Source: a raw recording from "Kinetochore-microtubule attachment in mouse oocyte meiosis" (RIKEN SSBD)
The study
The authors ask how the stability of kinetochore-microtubule attachments is regulated in time and space during meiosis I in mouse oocytes, and how this relates to bivalent stretching, Aurora B/C kinase and kinetochore phosphorylation.

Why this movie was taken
It is one of eight listed recordings of oocytes with the same two markers, four filed under the first 5 h of meiosis I (including this one) and four under meiosis II. The collection presumably compares outer and inner kinetochore positions; its purpose is not stated. Left: fluorescence, with Hec1-mEGFP (outer kinetochore) green and tdTomato-CENP-C (inner kinetochore) magenta. Right: transmitted light, middle plane only. "Nuf" in the file name is unexplained (perhaps Nuf2). No drug or other treatment is stated. Fluorescence is a maximum projection of 17 confocal planes 1.5 µm apart, so depth is lost. 16 frames, about 19.5 min apart, 0 to 292.1 min; 3 are missing and black. The stage at time 0 is not recorded. Field 27 µm, 0.060 µm per pixel. Whole-field jumps are probably re-centring. Images are smoothed, gamma 0.8, with fixed contrast per channel; bleaching is uncorrected. The recording was not chosen for what it shows.
Question the movie was meant to answer (inferred): where are the outer and inner kinetochore markers, relative to each other and in the oocyte, and does this change over the recording?

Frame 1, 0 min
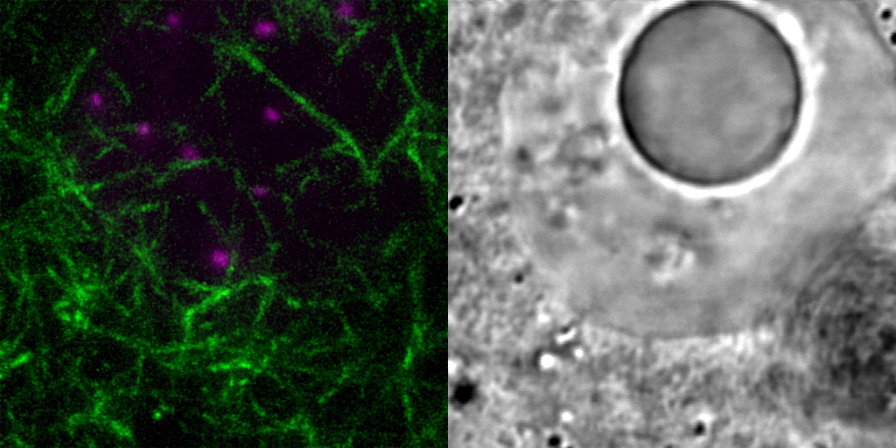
The oocyte is still in prophase I arrest, or only just leaving it, with its kinetochores shut away from microtubules. Its nucleus, the germinal vesicle, appears intact in transmitted light: smooth nucleoplasm with a sharp lower border against granular cytoplasm, around a compact nucleolus about 11 µm wide.

CENP-C sits on centromeric chromatin and marks the inner kinetochore. Hec1 belongs to the outer NDC80 complex, which binds microtubules. In mouse oocytes generally, nuclear envelope breakdown lets microtubules reach the 20 bivalents, a spindle assembles without centrioles, and attachments stabilise gradually over hours as bivalents stretch. The two markers can show when Hec1 joins CENP-C and how the two lie relative to each other as attachments form.

At this point they are separate. CENP-C forms about nine scattered nuclear foci in view; some may be clustered centromeres, and part of the nucleus lies outside the field. None carries a clear matching Hec1 focus. Hec1 instead decorates a cytoplasmic network of filaments, most likely microtubules, bound by exogenous Hec1 that the envelope keeps out, perhaps in complex with co-expressed Nuf2. The sparse filaments crossing the nuclear area probably lie above or below it, superimposed by the projection, so their overlap with CENP-C is not evidence of attachment.

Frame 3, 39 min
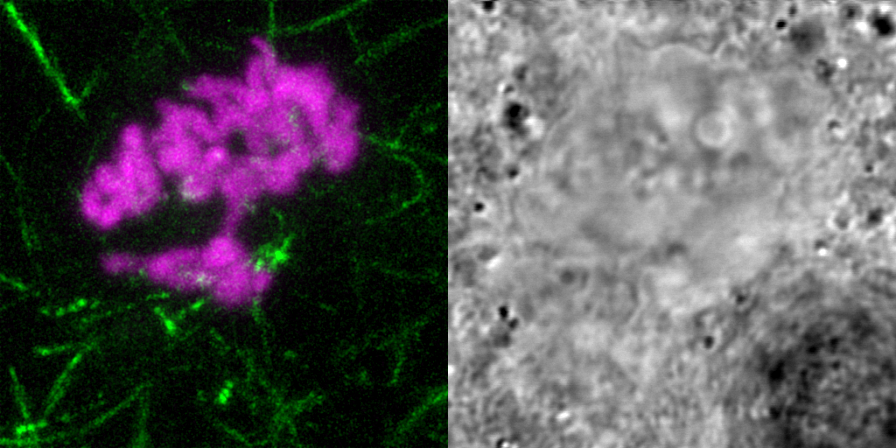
The oocyte has resumed meiosis: its germinal vesicle has broken down and its chromosomes have condensed and gathered. The envelope was probably already leaky at about 19 min. The nucleolus and part of the nuclear border were still visible then, but most of the diffuse CENP-C that filled the nucleoplasm at 0 min had gone, leaving foci and faint chromatin. Bleaching is an unlikely cause, because another oocyte of this series, with its nucleus intact, kept its diffuse pool over the same interval. The foci had become elongated or paired and carried matching Hec1, so cytoplasmic Hec1 probably reached the kinetochores as the envelope became permeable. By 39 min the nucleolus is gone, at most faint wavy traces of the border remain, and the chromosomes form a lobed mass about 18 µm across.

CENP-C now coats whole chromosomes far more brightly, so it no longer picks out inner kinetochores alone. The condensed arms have probably captured excess tagged protein released from the nucleoplasm, perhaps with newly made protein. Hec1 shows only as small patches on the mass, some likely kinetochores. A brighter Hec1 cluster at the edge may be microtubules gathering there, perhaps around an organising centre. The cytoplasmic filaments are sparser, and no bipolar spindle is evident.

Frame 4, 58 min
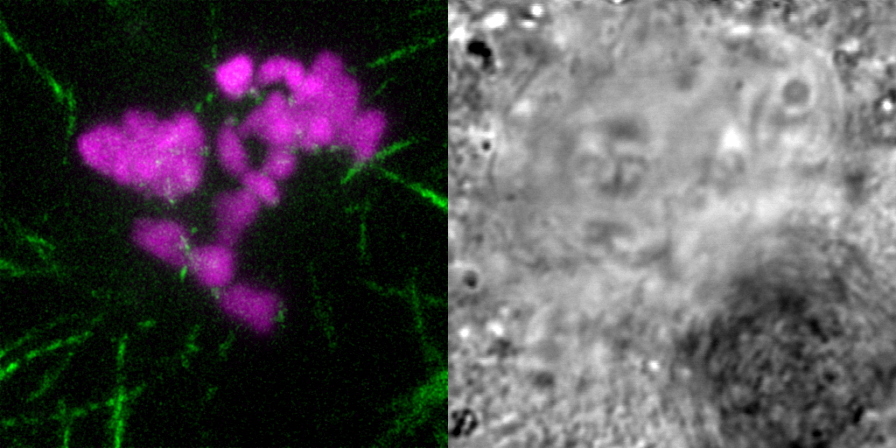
The chromosomes are compacting and coming apart into separate bodies, while no spindle yet arranges them. The lobed mass has opened into a dense clump, a second cluster and a chain of smooth, rounded bodies, some only about 2–3 µm wide and probably individual bivalents. Condensation probably drives much of this, perhaps helped by early microtubule forces. Their overall spread remains about 17–18 µm, with no plate and no clear bivalent stretching.

Hec1 now appears as small, dim spots, many at chromosome edges or ends, as expected of outer kinetochores on mouse chromosomes, whose centromeres lie near one end. CENP-C still coats whole chromosomes, so the distance from inner to outer kinetochore cannot be read. A few short Hec1 rods between chromosomes may be local microtubules, but attachment is not shown. The bright Hec1 cluster at the edge has gone, which weakens the idea of a lasting organising centre there. Long filaments persist mainly outside the granule-poor former nuclear region.

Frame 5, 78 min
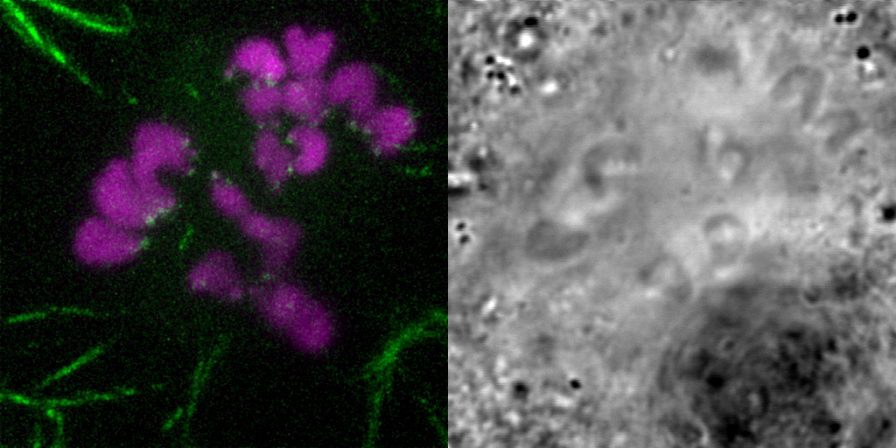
The chromosomes are separating further and spreading around a central space, with many of their kinetochores facing inward. The dense clump seen at 58 min has resolved into about three rounded or curved bodies, and the greatest spread has grown from roughly 18 to 21 µm. In other mouse oocytes, microtubules assembling in the middle push chromosomes outward before the spindle becomes bipolar; this may be starting here. The Hec1 haze between the chromosomes is faint, however, and a microtubule ball is not shown.

Hec1 spots are now clearer at chromosome tips and margins, several bordering the central space. One C-shaped body, probably a bivalent, carries spots at both ends, which would fit its homologous kinetochores, though neighbours overlap in projection. A few tips are small CENP-C bumps with overlapping Hec1, but the CENP-C coat still hides the inner-to-outer separation. There is no plate or clear stretching, and the long filaments remain peripheral.

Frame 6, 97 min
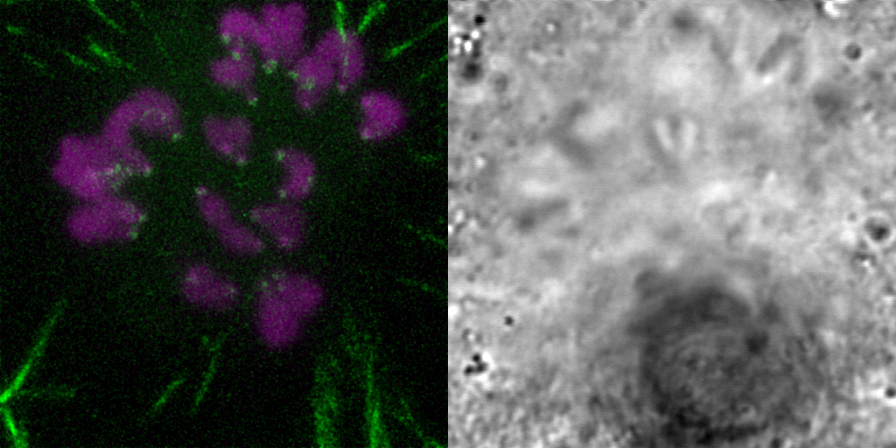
The bivalents are separating into individual bodies, and many kinetochores still face inward, but no bipolar spindle has formed. The crowded upper group has opened up and left several bodies apart within the central space, while the whole set still spans about 21 µm. Chromosomes are therefore spacing out rather than spreading much further. The C-shaped bivalent still carries Hec1 at both ends, and an elongated neighbour keeps a capped tip, so these kinetochore positions are persistent.

The Hec1 haze among the chromosomes is slightly stronger, perhaps from fine, unresolved microtubules or soluble protein. Surrounding filaments now point more radially toward the chromosomes, which suggests microtubules are reorganising around them. One crosses a chromosome near the edge, but projection prevents reading this as attachment.

The CENP-C coat is dimmer, through bleaching or loss from arms, and a few brighter CENP-C foci now show at tips overlapping Hec1. Inner and outer kinetochores are not yet clearly resolved, and bivalents show no aligned stretching.

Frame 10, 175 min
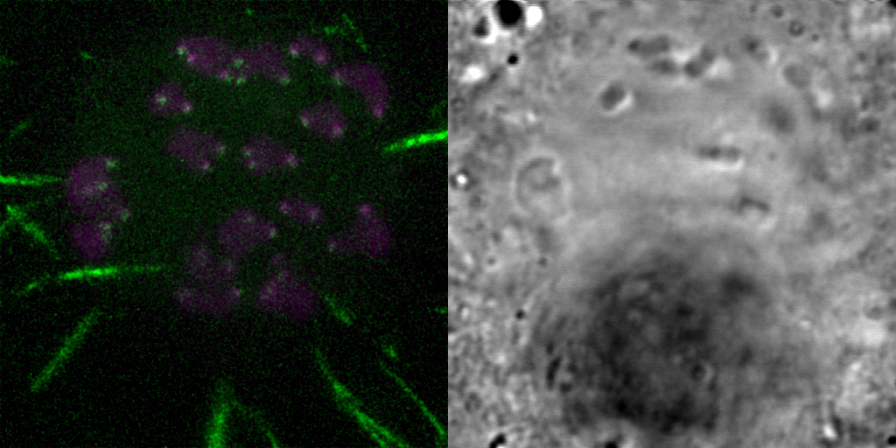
The bivalents are turning so that their paired kinetochores point in opposite directions, probably as a spindle begins to form among them. At 117 min they still ringed a central space with most kinetochores facing inward. After two missing frames, several bivalents carry Hec1 spots at opposite ends, roughly 1.6–2.6 µm apart, and many of these pairs lie along a similar axis. In transmitted light, some of the same bivalents are short rods in a smooth, granule-poor zone with faint streaks along that axis. Hec1 haze has also strengthened across this zone, consistent with unresolved spindle microtubules, and the filaments outside it now point more directly toward the chromosomes than at 117 min.

This suggests early biorientation and perhaps modest stretching, but attachment and tension are not shown. The set still spans about 21 µm, a group remains at one side, and there are no clear poles or plate.

The CENP-C coat has dimmed by about 40% since 117 min, while the kinetochore foci have kept their brightness. Bleaching alone should dim both, so the tagged protein is probably leaving the arms while it stays, or is replaced, at kinetochores. The foci overlap Hec1, so inner and outer layers remain unresolved.

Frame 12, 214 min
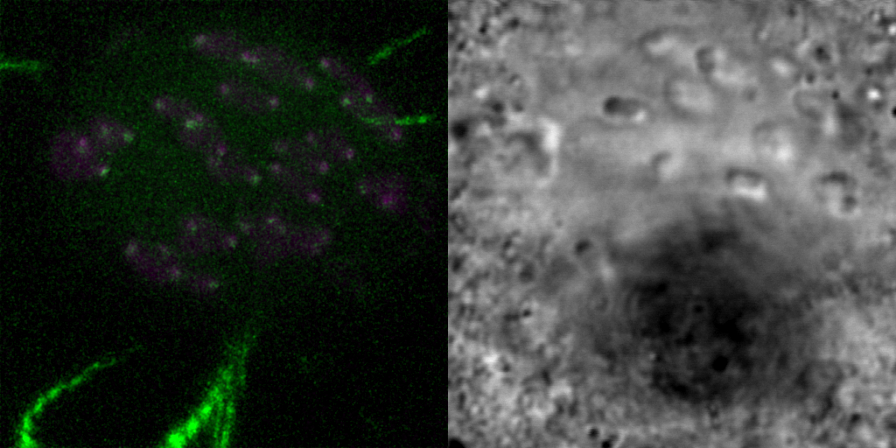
The bivalents are becoming bioriented and probably stretched, as expected when a spindle pulls homologous kinetochores apart. At 195 min more pairs of kinetochore spots lay along one oblique axis. By 214 min many bivalents are slender bodies with CENP-C and Hec1 at opposite ends, about 2.4–3.5 µm apart compared with 1.6–2.6 µm at 175 min. Some neighbours line up end to end, so a few pairings are uncertain, and projection hides tilt. The shared direction and greater spacing suggest growing tension, though stable attachment is not shown.

Hec1 haze fills a broad oval around the bivalents, consistent with unresolved spindle microtubules. Very faint streaks with CENP-C signal but no Hec1 spots lie just outside the bivalents at two opposite ends, roughly along the shared axis. They may mark forming spindle poles, because in meiosis II oocytes of this series the same signal caps both ends of the spindle. Alignment is incomplete: clusters at opposite sides remain rounded, and the set still spans about 22 µm without a plate. Outside, the filaments are fewer, and some form a thick bundle whose frayed end points toward the chromosomes.

The CENP-C coat keeps dimming faster than the kinetochore foci, so arms are probably still losing it in addition to any bleaching. At kinetochores it still largely overlaps Hec1, so the layers remain unresolved.

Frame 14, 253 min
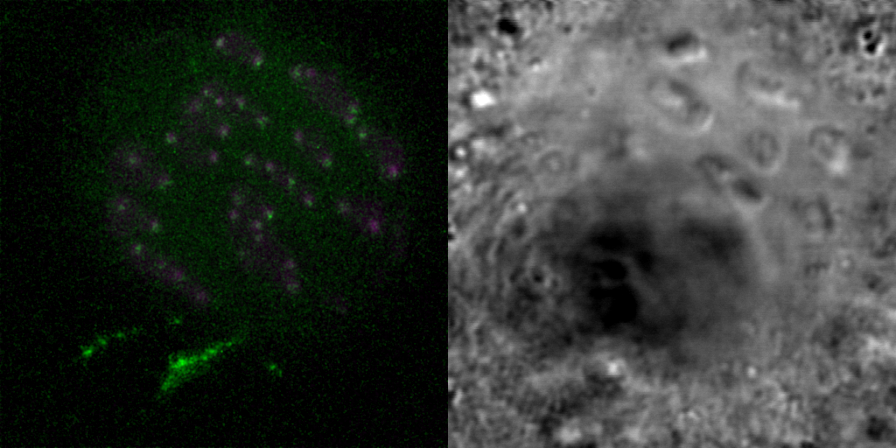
The bivalents are drawing closer together while keeping their bioriented arrangement, probably because spindle forces are bringing outlying ones inward. After the missing frame, the set's greatest spread has fallen from about 22 to 18–19 µm, and the cluster that stood apart at one side now lies near its neighbours. Many Hec1/CENP-C pairs still share the oblique axis, matched by rod- or oval-shaped bivalents in transmitted light. However, bivalents remain scattered along that axis, so congression is incomplete and there is no plate.

The clearer kinetochore pairs are mostly about 2–3 µm apart, with a few possible pairs near 4 µm. This shows no general further stretching, so steadily growing tension is unsupported.

Hec1 haze envelops the bivalents as a nearly round body about 18–20 µm across, so the spindle is not yet clearly elongated. Faint curved bodies with CENP-C signal but no Hec1 spots still lie at two opposite ends of it, which supports their being forming poles. Outside, filaments have largely disappeared and the thick bundle is reduced to a short wedge, perhaps by disassembly or movement out of the imaged depth; incorporation into the spindle is not shown. The inner and outer markers still largely overlap.

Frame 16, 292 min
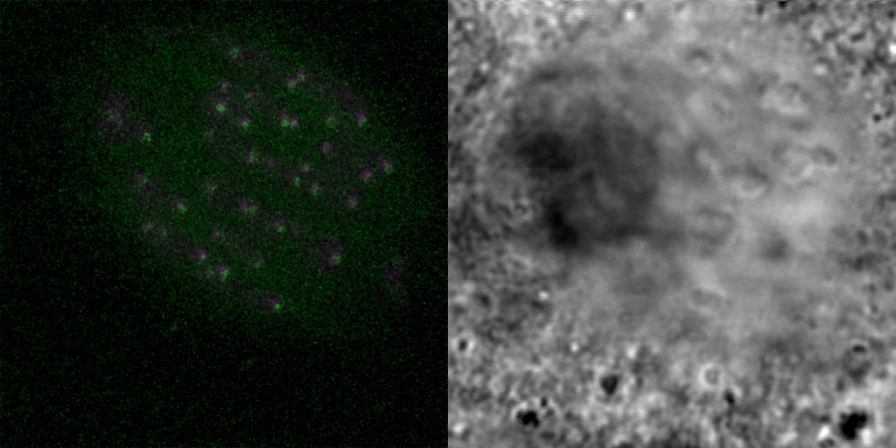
The oocyte is still in prometaphase I, holding its bivalents bioriented while the spindle becomes bipolar around them. Hec1 haze, nearly round at 253 min, is now an oval about 21 by 16 µm, drawn out along the axis shared by most kinetochore pairs and consistent with unresolved spindle microtubules. Faint bodies with CENP-C signal but no Hec1 spots lie outside the bivalents toward its opposite ends, about 20 µm apart. In meiosis II oocytes of this series the same signal caps both ends of the spindle, so these are probably spindle poles rather than bivalents, though why it collects there is unknown.

Clearer pairs remain about 2–3.6 µm apart, so stretch has levelled off rather than grown, and homologues show no anaphase separation. The bivalents still lie scattered along the axis without a plate. Leaving out the pole bodies, they span about 18–19 µm, so the set has stayed as compact as at 253 min.

The peripheral filament bundle was gone by 273 min, through disassembly or movement out of the imaged depth.

CENP-C is now mainly kinetochore foci on very faint chromosomes. Hec1 sits about 0.13 µm to the same side of CENP-C at most kinetochores, whichever way they face, so this is channel misalignment. Comparing opposite ends of bivalents cancels it and leaves too little outward displacement to establish separate layers.

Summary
Kinetochores link each bivalent to microtubules so that a spindle can orient and stretch it. At 0 min the oocyte was in or just leaving prophase arrest: CENP-C marked nuclear centromeres and filled the nucleoplasm, while Hec1 decorated cytoplasmic filaments, probably microtubules. By about 19 min most of the diffuse CENP-C had left the nucleoplasm and Hec1 had joined the CENP-C foci, so the envelope was probably leaky; by 39 min the nucleus had broken down and the condensed chromosomes had gathered. Between 58 and 97 min the bivalents separated around a central space with many kinetochores facing inward, a layout that pushing by central microtubules could produce. By 175 min, after two missing frames, many kinetochore pairs lay at opposite ends of bivalents, and by 214 min they shared one oblique axis, with spacing of 2.4–3.5 µm compared with 1.6–2.6 µm. This suggests biorientation and tension. At 253–292 min spacing showed no sustained increase, the bivalents stayed more compact, and Hec1 haze changed from nearly round to an oval along the shared axis, with faint probable poles at its ends. The oocyte ended in prometaphase I, without a plate or anaphase. Stable attachment was never shown directly.

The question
The movie answers this partly. The markers begin apart, with CENP-C in the nucleus and Hec1 on cytoplasmic filaments (0 min), then coincide at kinetochores from about 19 min. Their arrangement changes from scattered, to partly inward-facing (78–117 min), to opposite ends of aligned bivalents (175–292 min). The finer layering is not established. CENP-C coats whole chromosomes from 39 min and obscures the inner kinetochore. When distinct foci emerge (175–292 min), Hec1 is displaced by about 0.13 µm in nearly the same direction across the field, and in other oocytes of the series too, so this is channel misalignment. Comparing the two ends of each bivalent cancels it: the remaining outward displacement averages near zero at 175–214 min and perhaps 40 nm at 253–292 min, too little to trust with dim signal and projection. In other mouse oocytes, centromere-to-kinetochore distance increases in stretched inner bivalents at metaphase (PMC12457643), a stage not reached here. The small field also leaves position relative to the oocyte cortex unknown.

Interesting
1. Hec1 decorates cytoplasmic filaments away from kinetochores. Some form thick bundles (78–214 min) that vanish by 273 min. Excess Hec1, perhaps with Nuf2, may bind and even bundle microtubules. Decoration is clear, but filament identity is probable and bundling speculative. Test with a tubulin marker, nocodazole, lower expression and a microtubule-binding Hec1 mutant.

2. Hec1 joins CENP-C foci at about 19 min, while the nucleolus and part of the nuclear border persist but the diffuse nuclear CENP-C has largely gone. Outer kinetochores probably assemble as the envelope leaks, before it is visibly dismantled. Confidence is moderate, because the order within this interval is unseen. Test with faster imaging, a labelled dextran to report permeability, and endogenous Hec1 staining.

3. CENP-C spreads over whole chromosomes after breakdown, then the coat fades about 15-fold (58–292 min), while kinetochore foci lose less than a fifth of their brightness between 117 and 292 min. Other oocytes of the series show the same divergence. Excess protein probably binds arms weakly and leaves; bleaching alone cannot explain the difference, though replacement at kinetochores could contribute. Test with lower expression, unilluminated controls, photobleaching recovery and endogenous CENP-C staining.

4. Faint bodies with CENP-C signal but no Hec1 spots lie at opposite ends of the Hec1 haze (214–292 min). They resemble pole caps seen in meiosis II oocytes of this series, so they are probably spindle poles. Whether they contain tagged CENP-C is unknown. Test with a pericentrin marker and uninjected controls.

